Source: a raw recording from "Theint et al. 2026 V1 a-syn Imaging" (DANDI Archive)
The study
Lewy body dementias involve alpha-synuclein aggregates in cortical neurons and impaired visual perception. Thy1-jRGECO1a mice were injected in primary visual cortex (V1) with alpha-synuclein pre-formed fibrils, which seed aggregates, or a control solution, then imaged awake through a cranial window over the following months.

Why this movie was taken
It is one of many recordings, with or without visual stimuli, made to compare activity between groups and over time. Here the awake, head-fixed mouse faces a black screen 7 months after injection; the file does not say which injection. Two-photon imaging, upper layers of V1, depth not given. jRGECO1a brightens in neurons and their processes when they fire; it does not report aggregates. Left: fluorescence. Right: same field, rise above each pixel's 30th percentile in this clip, black 0% to white +61%; faint flickering grain is photon noise. 150 frames, 0-59.6 s, about 0.4 s apart, each averaging 4 raw 10 Hz frames, so fast events are blurred. The clip is 600 of 3000 raw frames. Pixels 1.1 µm. Frames are rigidly aligned; motion in depth remains and bleaching is uncorrected. The picture may be rotated or mirrored.

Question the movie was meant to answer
How much spontaneous activity is there in this field, where, and when?

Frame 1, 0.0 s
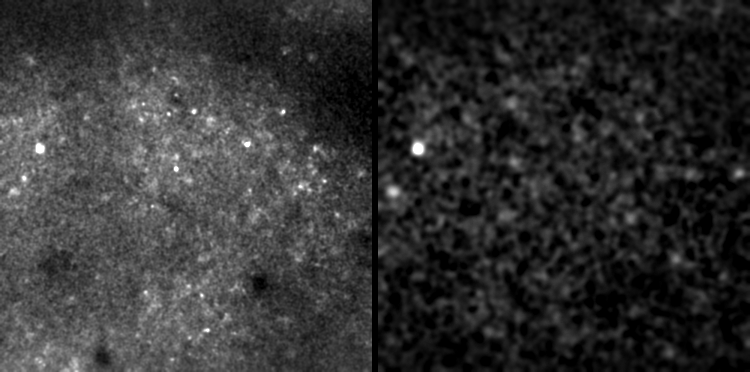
These are upper-layer neurons of primary visual cortex, where, in Thy1-jRGECO1a lines, the indicator is carried mainly by excitatory pyramidal cells and is kept out of the nucleus by an export signal (PMC6181368). Their spikes open voltage-gated calcium channels, and calcium binding brightens jRGECO1a within tens of milliseconds. In anaesthetized V1 of these lines the signal then halves in about 0.11-0.18 s (PMC6181368), so a brief burst leaves little after one or two frames here. With a black screen there is little patterned visual drive, so activity should come mainly from recurrent cortical input and from the animal's arousal and movement. The experiment asks whether seeded alpha-synuclein changes this spontaneous firing; this one clip, with the injection unknown, cannot settle that.

Dim, grainy neuropil, the mesh of dendrites and axons, fills most of the field. The dark patches and shaded border are probably blood vessels, which lack indicator and block light. Steady puncta about 3-6 µm across are probably jRGECO1a stored in lysosomes (PMC4846379) or processes cut across, so brightness alone does not mean firing.

At this moment few cells are active. One body 9-11 µm across, the size of a small soma, is far above its own baseline, and a weaker site is active nearby. Both rises may have begun before the clip. Most bright puncta show no matching rise, but the neuropil as a whole is about 6% above its own baseline, as weak input shared across the field would produce.

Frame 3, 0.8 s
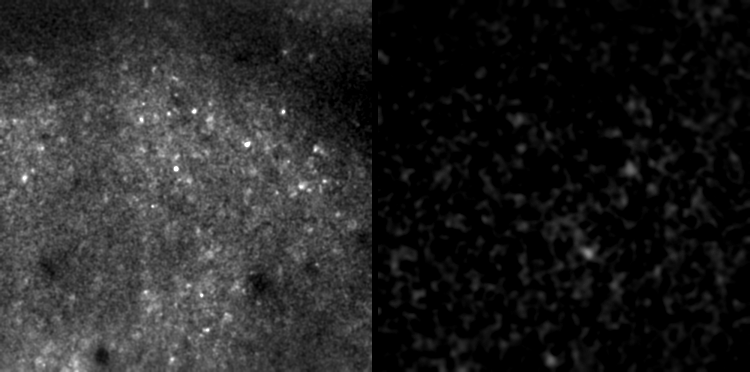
The strongly active cell falls back to its own baseline within this interval as its firing stops. Less than half of its rise is left 0.4 s later and almost none by 0.8 s; its weaker neighbour disappears even sooner. The simplest account is that a brief burst of spikes ended, pumps and exchangers cleared calcium, and jRGECO1a unbound and dimmed. That speed is normal for this indicator, so no loss of focus is needed to explain it.

Other cells take over briefly. At 0.4 s two sites about 40 µm apart in the lower half rise by roughly 25-40%, just as the neuropil reaches about 8% above baseline, and both are gone by 0.8 s. By then the neuropil has dropped below baseline over most of the field, while one site below the centre is already raised by about 30%. The steady puncta keep their contrast through this drop, which argues against tissue slipping out of focus and favours a real fall in calcium among the many axons and dendrites of the neuropil. A short episode of shared input that recruits a few cells and then ends would fit.

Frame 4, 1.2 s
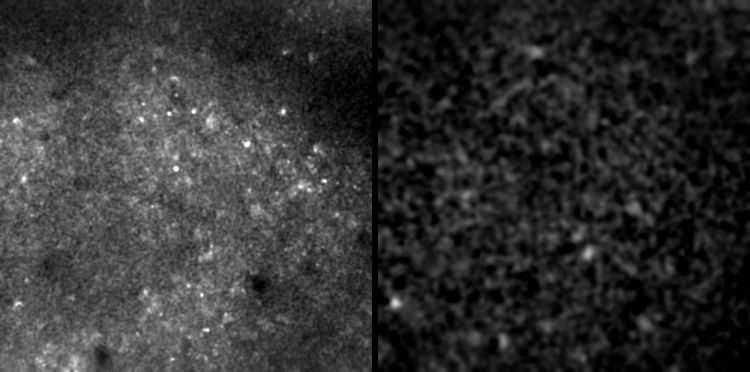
The neuropil rises again across nearly the whole field, from about 2% below baseline at 0.8 s to 5% above it at 1.2 s. Many axons and dendrites probably take up a little calcium together, as shared recurrent input or a change in arousal can produce in awake cortex; in other V1 recordings, stimulus-independent neuropil fluctuations are coherent over at least 200 µm (PMC5519560). The steady puncta and the dark vessel-like patches keep their contrast meanwhile, so movement in depth is a poor explanation for the swing.

Against that background, one small body near the lower side edge rises clearly, by nearly 40%, as a bright spot appears there in the fluorescence. It is probably a soma or thick process filling with calcium after spikes. Another site, below the field's centre, stays raised from 0.8 s, so its activity lasts at least two frames and is not grain. A faint thin streak higher up may be a dendrite, but its rise barely exceeds the grain. Firing in compact bodies still looks sparse beside the weak field-wide response.

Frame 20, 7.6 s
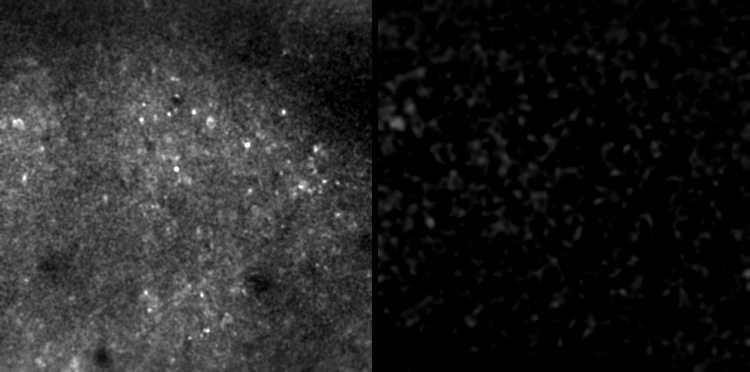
The network keeps firing sparsely, with activity passing among scattered sites rather than spreading from one. Both sites active at 1.2 s are back in the grain by 2.4 s, when a few weaker ones rise elsewhere. The strongest event of the stretch comes at 3.6 s, when a soma-sized body beside a vessel-like patch near the lower edge jumps by about 70%, leaving less than half of that at 4.0 s and little by 4.4 s. A second lower body, round and soma-sized, rises at 4.0 s and fades over about a second. At 4.8 s a site in the upper side part fires with another below the centre, and at 5.2-5.6 s two compact sites far apart are up. The round soma above the centre, visible even when inactive, brightens by about 30% at 3.6-4.0 s and again at 5.2-5.6 s. Each rise fades within about a second, as expected if a cell fires a brief burst and then clears its calcium. Their scatter suggests separate small inputs.

By 7.6 s the neuropil has fallen about 4% below baseline over most of the field, slightly more in the lower half, and hardly any site is raised. The steady puncta and dark patches keep their contrast, so this is more likely a lull in shared input than tissue leaving focus.

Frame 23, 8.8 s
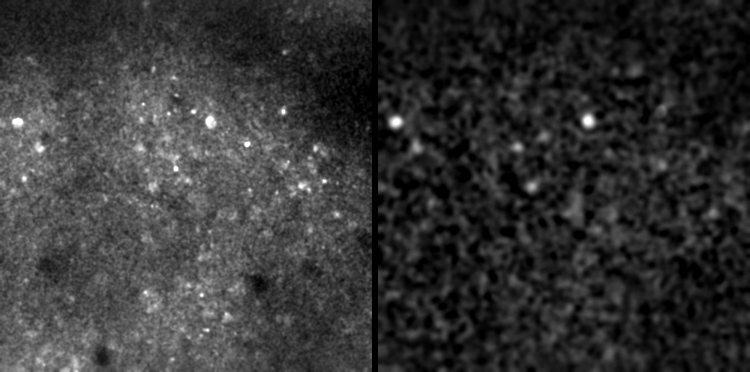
Two neurons about 210 µm apart, half the field, now fire strongly and nearly together, the strongest pairing since the clip began. The soma above the field's centre, at baseline at 8.0 s, jumps far above it by 8.4 s and stays high at 8.8 s. A compact body near the side edge starts more weakly at 8.4 s and peaks at 8.8 s. A fast rise followed by a sustained signal fits a burst of spikes loading calcium faster than the cell can clear it. The later peak could mean a later or longer burst, but at 0.4 s per frame it cannot show that one drives the other.

Several weaker sites join by 8.8 s, mostly in this upper half, while a small lower one active from 8.0 s fades. The neuropil climbs with them, from about 4% below baseline at 7.6 s to 6% above it at 8.8 s. Shared recurrent input or a change in arousal could raise the neuropil and recruit such a loose group of cells. The steady puncta do not brighten or dim with the swing, so movement in depth is not needed to explain it.

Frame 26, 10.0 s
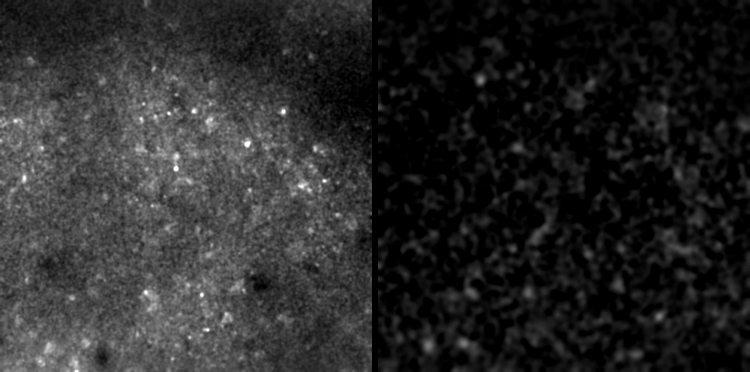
The two strongly active neurons stop firing at nearly the same time. By 9.2 s each has lost about two thirds of its rise, and both are at baseline by 9.6 s. That tail is what calcium clearance should leave after a burst: in anaesthetized V1 of Thy1-jRGECO1a mice the signal halves in about 0.11-0.18 s (PMC6181368), so most of it goes within one 0.4 s frame. Two distant cells fading together need not mean lost focus; the input they shared may simply have ended.

Firing passes to other cells. An upper-central site, weak at 8.8 s, rises clearly to about 40% at 9.2 s and is nearly gone by 9.6 s. Another near the field's centre appears at 9.2 s and lingers, fainter, at 9.6 s, and the lower side-edge cell active at 1.2 s brightens again at 9.2 s. A short oblique streak at 10.0 s could be a dendrite, but it barely exceeds the grain.

The neuropil is highest at 9.2 s, about 7% above baseline, and falls back to baseline by 10.0 s, when only weak scattered sites remain. The steady puncta keep their contrast, so shared input probably declined.

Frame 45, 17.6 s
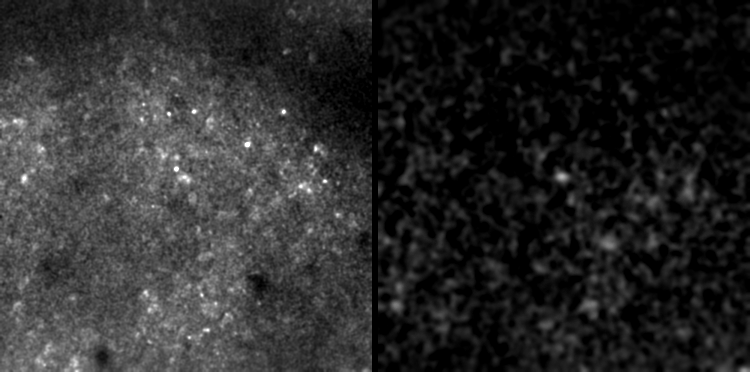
Sparse firing continues in V1, and the active set turns over within about a second. At 10.8 s the side cell that was active at 0.0 s fires again, with its weaker neighbour and at least two other sites; most are gone by 11.6 s. Two neurons in the lower half then brighten strongly at 12.0-12.4 s. One shows a bright ring around a darker centre, as expected for a soma whose nucleus excludes the indicator, making it one of the more convincing cells so far. Both are near baseline by 12.8 s, consistent with short bursts and clearance.

The neuropil rises to about 5% at 15.2 s and falls below baseline by 16.4 s, with the steady puncta showing no clear change, so shared input that waxes and wanes is likelier than movement. Three sites in the upper half stand out during that fall, so they are not part of a field-wide brightening; one is the soma above the centre. At 17.2 s the lower side-edge cell gives the strongest event of this stretch after the ring-like cell's, and is down by almost two thirds at 17.6 s. One central site active at 16.0-16.4 s returns to baseline and is raised again at 17.6 s, so it fired twice.

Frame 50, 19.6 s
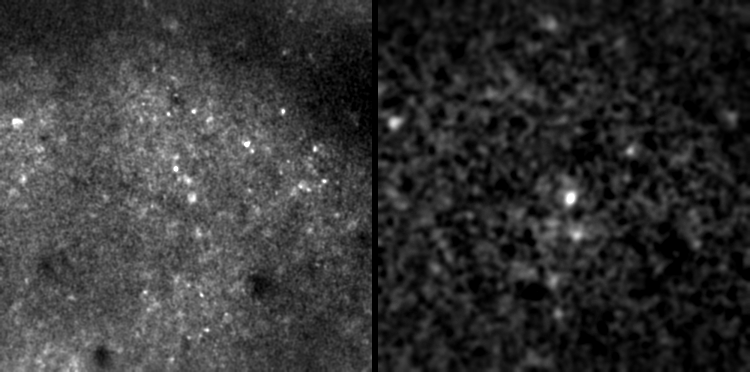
V1 recruits several separate neurons or processes in two brief episodes, with a quiet gap between. A round, soma-sized structure below the centre, faintly raised at 17.6 s, fires strongly at 18.0 s and is back to a residue by 18.4 s. A body near the shaded border begins rising at 18.0 s, peaks at 18.4 s, leaves a residue at 18.8 s and is almost at baseline by 19.2 s, a graded rise and decay that fits calcium loading and clearance. The rise fills an area about 10 µm across around a steady punctum half that width, so the active structure is probably a soma and the punctum stored indicator inside or beside it; in other jRGECO1a neurons such puncta lie in lysosomes (PMC4846379). An oblique diffuse patch at 18.4 s, reaching toward the soma-like site, could be active dendrites or local neuropil.

By 19.2 s the field is quiet. At 19.6 s a different small body near the centre jumps up, with a weaker, elongated neighbour about 40 µm away, and the side-edge cell active at 18.0 s brightens again. The neuropil rises to about 6% with them while the steady puncta do not change, so shared input probably recruits both.

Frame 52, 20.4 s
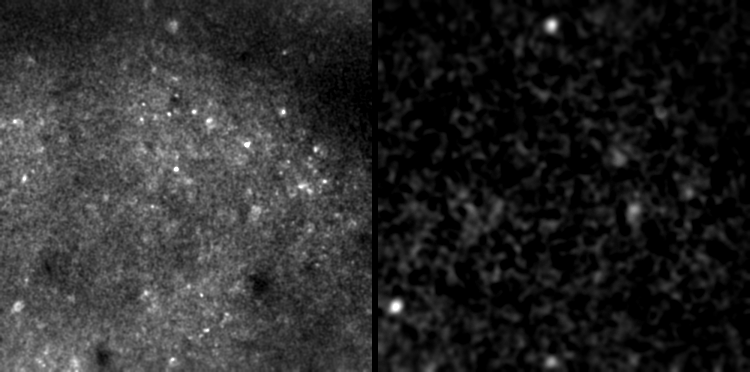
Activity passes from one set of neurons to another as the earlier calcium signals clear. The small body near the centre fades in steps, leaving a clear residue at 20.0 s and none by 20.4 s, as expected when a short burst ends and calcium is pumped out. Its elongated neighbour and the side-edge cell lose about half their rise at each step.

Meanwhile a round, soma-sized body in the shaded border, raised at 19.6 s, climbs through 20.0 s to a strong peak at 20.4 s, probably from sustained or repeated spiking. The lower side-edge cell, last active at 17.2 s, is weak at 20.0 s, then jumps. They lie far apart, so common input is possible but no direct link is shown. Weaker sites, including an elongated soma-sized one right of centre, join by 20.4 s.

The neuropil falls from about 6% at 19.6 s to 1-2% above baseline at 20.0 s and stays there, while the steady puncta keep their contrast. The shared input behind the 19.6 s group has probably ended, and the two strong rises that follow come from cells firing on their own schedule.

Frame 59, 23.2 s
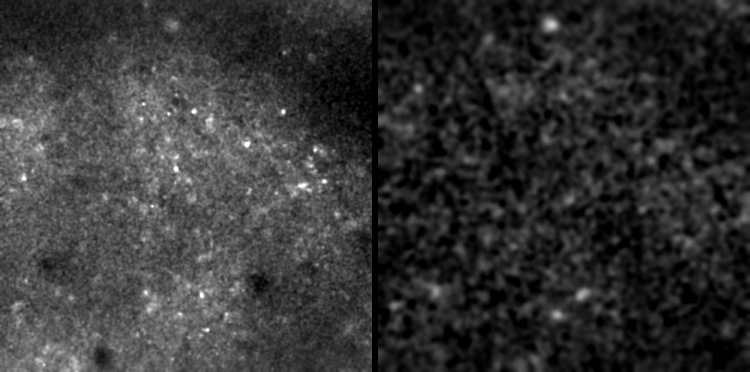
V1 recruits several strong cells in turn, then briefly quietens. The soma above the field's centre, barely above the grain at 20.4 s, jumps to the top of the scale by 20.8 s, holds at 21.2 s, is reduced by 21.6 s and is at baseline by 22.4 s. A plateau with a stepped fall fits a sustained burst followed by calcium clearance. A compact site below the centre builds more slowly and is at its highest at 21.6 s, after the first has declined, so the two overlap without a shared time course. That favours separate spiking.

The elongated right-hand cell peaks at 20.8 s, while the border and side-edge cells fade by 21.2 s. Briefer sites follow, including one near the bottom at 22.4 s.

By 23.2 s the neuropil has risen over both halves of the field, to about 6%, and the border body brightens again, almost as a new event after more than a second at baseline. The steady puncta keep their contrast, so this looks like shared input returning, with the border body firing anew within it, rather than tissue moving in depth.

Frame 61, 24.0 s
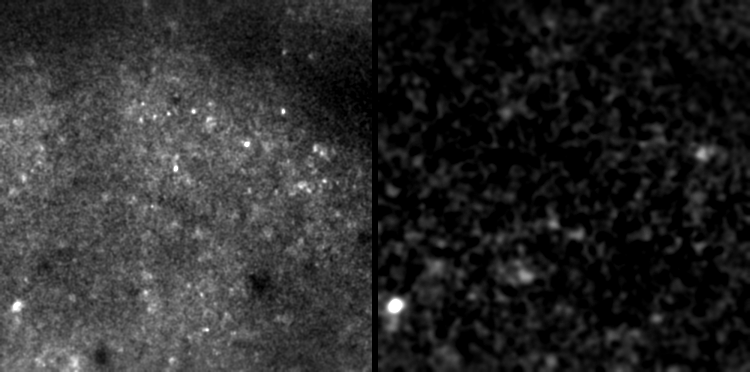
One cell near the lower side edge dominates this interval. It is barely raised at 23.2 s, reaches the top of the scale by 23.6 s and holds there at 24.0 s, with a bright body in the fluorescence to match. A fast rise and sustained signal fit a burst, or repeated spikes loading calcium faster than the cell clears it. Its fluorescence doubles, the largest rise so far, and climbs little between 23.6 and 24.0 s, though the capped scale may hide more. It is at the same place as the cell that fired at 1.2, 9.2, 17.2 and 20.4 s, so one neuron is probably firing again and again. A faint extension beneath it could be a dendrite.

Two other sites join at 23.6 s: the elongated one just below the centre has lost half its rise by 24.0 s, while one among the side puncta fades more slowly. The border body's signal is mostly gone by 24.0 s. A diffuse patch in the lower half lingers, perhaps dendrites or local neuropil.

The neuropil stays about 6% above baseline through 23.6 s, when many weaker sites are up, and falls to near 1% by 24.0 s, with no clear change in the steady puncta. The edge cell stays bright after this shared rise has ended, which marks its burst as its own.

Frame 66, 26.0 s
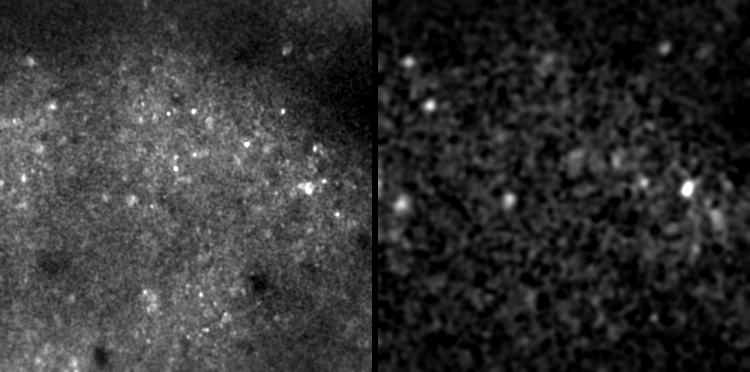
V1 moves from a long burst in one cell to the near-simultaneous recruitment of several. The lower side-edge cell fades in steps, still strong at 24.4 s, a residue at 24.8 s and near baseline by 25.2 s, as calcium clearance after its burst would produce.

By 24.8 s at least five distant sites are up, two of them separate bodies in the shaded border more than 100 µm apart. One is the border body active at 20.4 and 23.2 s; it peaks at 24.8 s and is gone by 25.6 s. The other is new, holds from 24.8 to 25.6 s and is fading at 26.0 s. A lower site on that side peaks at 25.2 s and decays. All three stand out at 25.2 s although the neuropil is then almost 4% below baseline, so they are not part of a field-wide brightening.

At 26.0 s one site among the side puncta jumps to the top of the scale, and at least four others across the upper and middle field rise as the neuropil climbs to about 6%. More sites are active now than at any earlier moment. Shared recurrent input or arousal could recruit them together. The steady puncta do not change, which argues against movement in depth.

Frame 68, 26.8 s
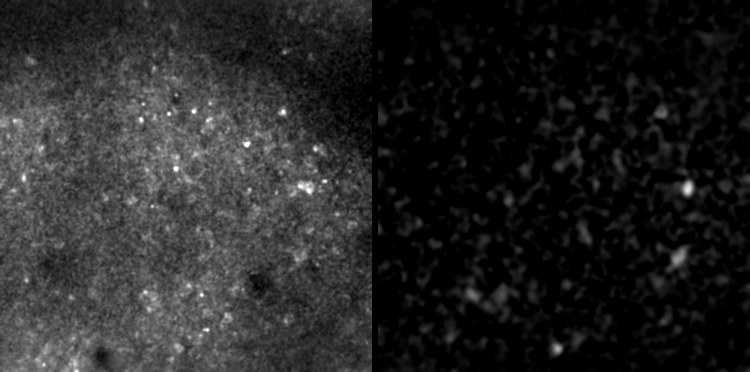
The group recruited at 26.0 s comes apart at different rates, so its members probably shared at most a brief common input. The site among the side puncta peaks at 26.4 s and is lower but still strong at 26.8 s, as a burst or repeated spiking followed by calcium clearance would produce. The mid-field site keeps most of its rise and the opposite-edge site about three quarters at 26.4 s, and both are weak by 26.8 s. The two upper sites and the border body lose more than half of theirs in one step, the loss expected from jRGECO1a when a short burst ends.

Activity also turns over into the lower half. A compact site near the bottom appears at 26.4 s and weakens, while an elongated one below the side puncta rises and persists, perhaps a small soma or thick dendrite.

The neuropil falls in both steps, from about 6% above baseline to 2% below it, and the steady puncta keep their contrast. Shared drive to the field is probably declining, while the sites that persist or start during the fall must have their own input.

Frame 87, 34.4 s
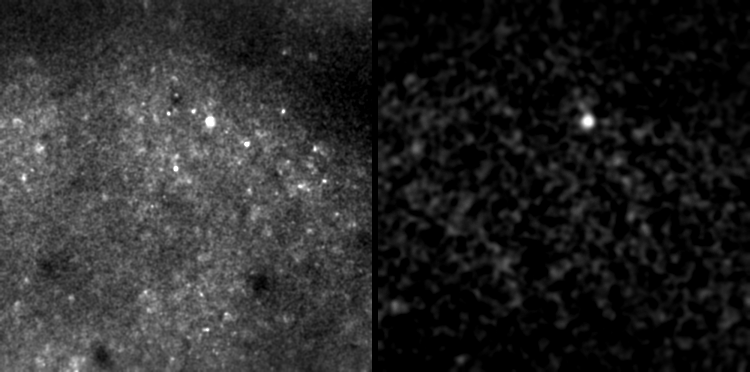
V1 passes through a very short silence and then fires in single neurons, one after another. At 27.6 s, with the neuropil about 5% below baseline, no site is clearly raised. By 28.0 s weaker sites are back in the lower half, and separate cells then fire strongly: a pair of lower sites at 28.4 s, the side cell from the start of the clip at 28.8 s, the side-edge cell at 29.6-30.0 s and a lower cell at 30.8 s.

The lower side-edge cell follows with a long event. It is raised by 31.6 s, peaks at 32.0 s, stays strong through 32.8 s and is a residue at 33.2 s, too long for one brief burst, so it probably kept spiking. As it fades, a separate body about 20 µm away brightens, joined by a site in the upper half; the two close neighbours may share input.

A second silence comes at 33.6-34.0 s, again with the neuropil low, and the steady puncta keep their contrast through it. At 34.4 s the soma above the centre is at the top of the scale. It is at the place active at 8.4 and 20.8 s, and more weakly at 16.4 s, so it is probably one cell that bursts repeatedly and irregularly.

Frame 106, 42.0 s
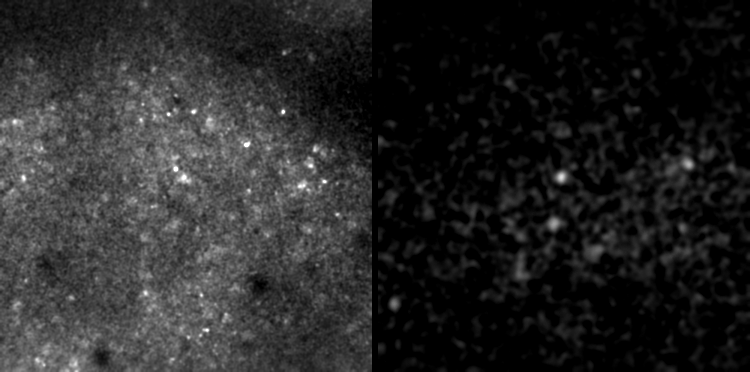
V1 keeps handing activity among small sets of neurons, and several cells recur. The soma above the centre stays high through 35.2 s and is down by 35.6 s, while a weaker site nearby is active from 34.8 to 36.0 s. At 36.0-36.8 s a ring-like body near the centre is at the top of the scale, joined at first by the elongated neighbour about 40 µm away. The same pair rose together at 19.6 s, so they may be linked cells, or a soma and its own dendrite. A site just beside them and one near the bottom join at 36.8 s; all are weak by 37.6 s. At 38.0 s another upper site fires.

At 39.6 s the side-edge cell fires strongly, with the distant ring-like lower cell. The lower cell drops to baseline by 40.0 s and fires again at 40.4 s, when the side cell from the start of the clip is also up.

At 41.2 s the neuropil rises to about 6%, then falls to 1% below baseline by 42.0 s, lower in the upper half. By then a body beside a steady punctum, a central site, one among the side puncta and the lower side-edge cell are raised. Recurrence in the same places, at different neuropil levels, favours real firing over noise or focus.

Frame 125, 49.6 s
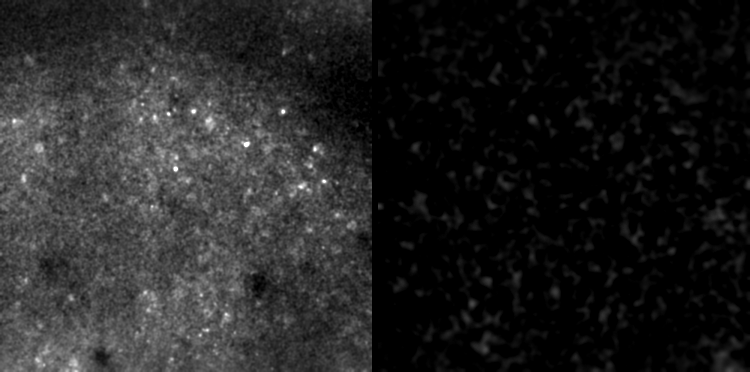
V1 alternates between silence and brief recruitment, again using small, changing sets of neurons. The 42.0 s sites are back in the grain by 42.8-43.2 s, and at 43.2-43.6 s, with the neuropil at its lowest so far, about 6% below baseline, no site is clearly raised. The steady puncta keep their contrast, so the network itself is probably quiet. A body near the upper corner opposite the side puncta breaks the silence alone, jumping by over 80% at 44.0 s while the neuropil is still low. The ring-like lower cell, diagonally across the field, joins only at 44.4 s as the neuropil rises, so the two overlap without starting together.

Both clear by 45.6 s, when two less active sites appear in the upper-central part. A site near the bottom peaks at 46.8 s, and the side cell from the start of the clip is raised at 47.2 s, dips at 48.0 s and returns at 48.4-48.8 s, so it probably fired twice. Other cells fire briefly, one near the same side edge at 47.6 s and one right of centre at 48.0 s. The ring-like lower cell also returns, more weakly, at 48.0-48.4 s.

By 49.6 s the neuropil is again about 3% below baseline and no site stands out.

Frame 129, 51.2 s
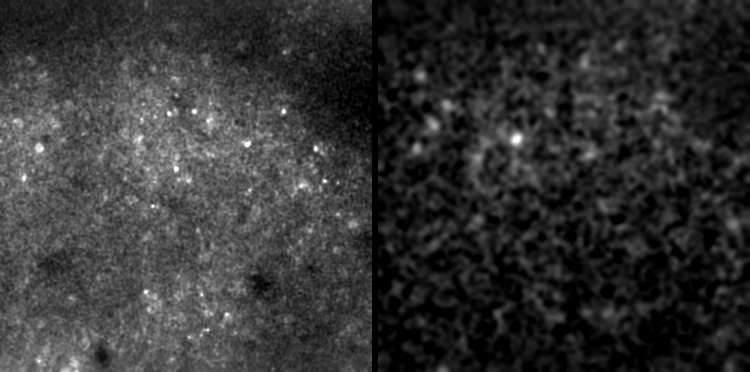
V1 leaves its brief lull as single neurons fire one after another, followed by a broader, weaker rise. A compact body beside a vessel-like patch in the lower side part of the field appears by 50.0 s, is still strong at 50.4 s and leaves only a faint residue at 50.8 s. This fits a short burst, or repeated spikes, then calcium clearance, and it happens while the neuropil is low, so a field-wide brightening cannot explain it. A faint streak near it at 50.0 s could be a dendrite, but it barely exceeds the grain.

Two soma-sized bodies near the bottom follow at 50.8 s and are gone by 51.2 s. A different compact site in the upper half then jumps to the top of the scale, while the side cell active at 47.2 and 48.4 s, weakly raised since 50.4 s, gains weak neighbours.

The neuropil rises in two steps to about 5%, most in the upper half, where it reaches nearly 9%, and more sites become active with it. The steady puncta keep their contrast, so arousal or shared input, stronger in the upper half, is a likelier cause than movement in depth.

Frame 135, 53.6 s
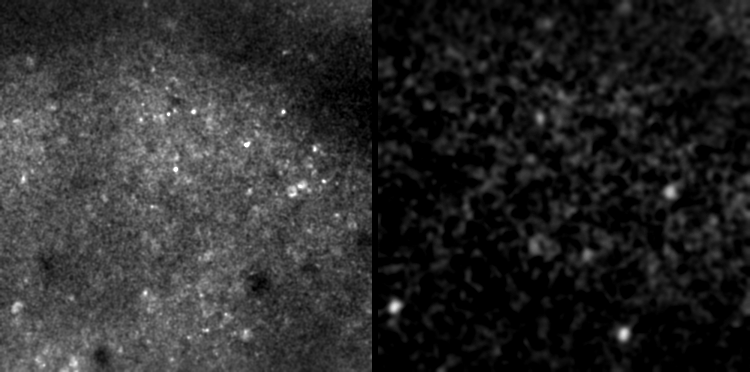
V1 again hands activity between small sets of neurons. The upper site from 51.2 s keeps about half its rise at 51.6 s, as calcium clearance would leave. A site among the side puncta then rises and decays, and the round side cell peaks at 52.0 s. Once it stops firing it is hardly brighter than the neuropil around it.

Two aligned sites near the centre brighten at 52.4 s along a faint streak and are almost gone by 52.8 s. They are the ring-like body and elongated neighbour that rose together at 19.6 and 36.0 s, so the pairing is unlikely to be chance: one cell and its dendrite, or two cells with shared input. At 53.2 s an upper site peaks and fades, while a body near the bottom climbs from faint to strong by 53.6 s. A soma-sized body beside the side puncta joins then.

The lower side-edge cell is strong at 52.0 s, weaker at 52.4-52.8 s, and rises again through 53.2 and 53.6 s. The neuropil around it stays close to its baseline and does not fall when the cell brightens, so repeated firing is likelier than a change of focus.

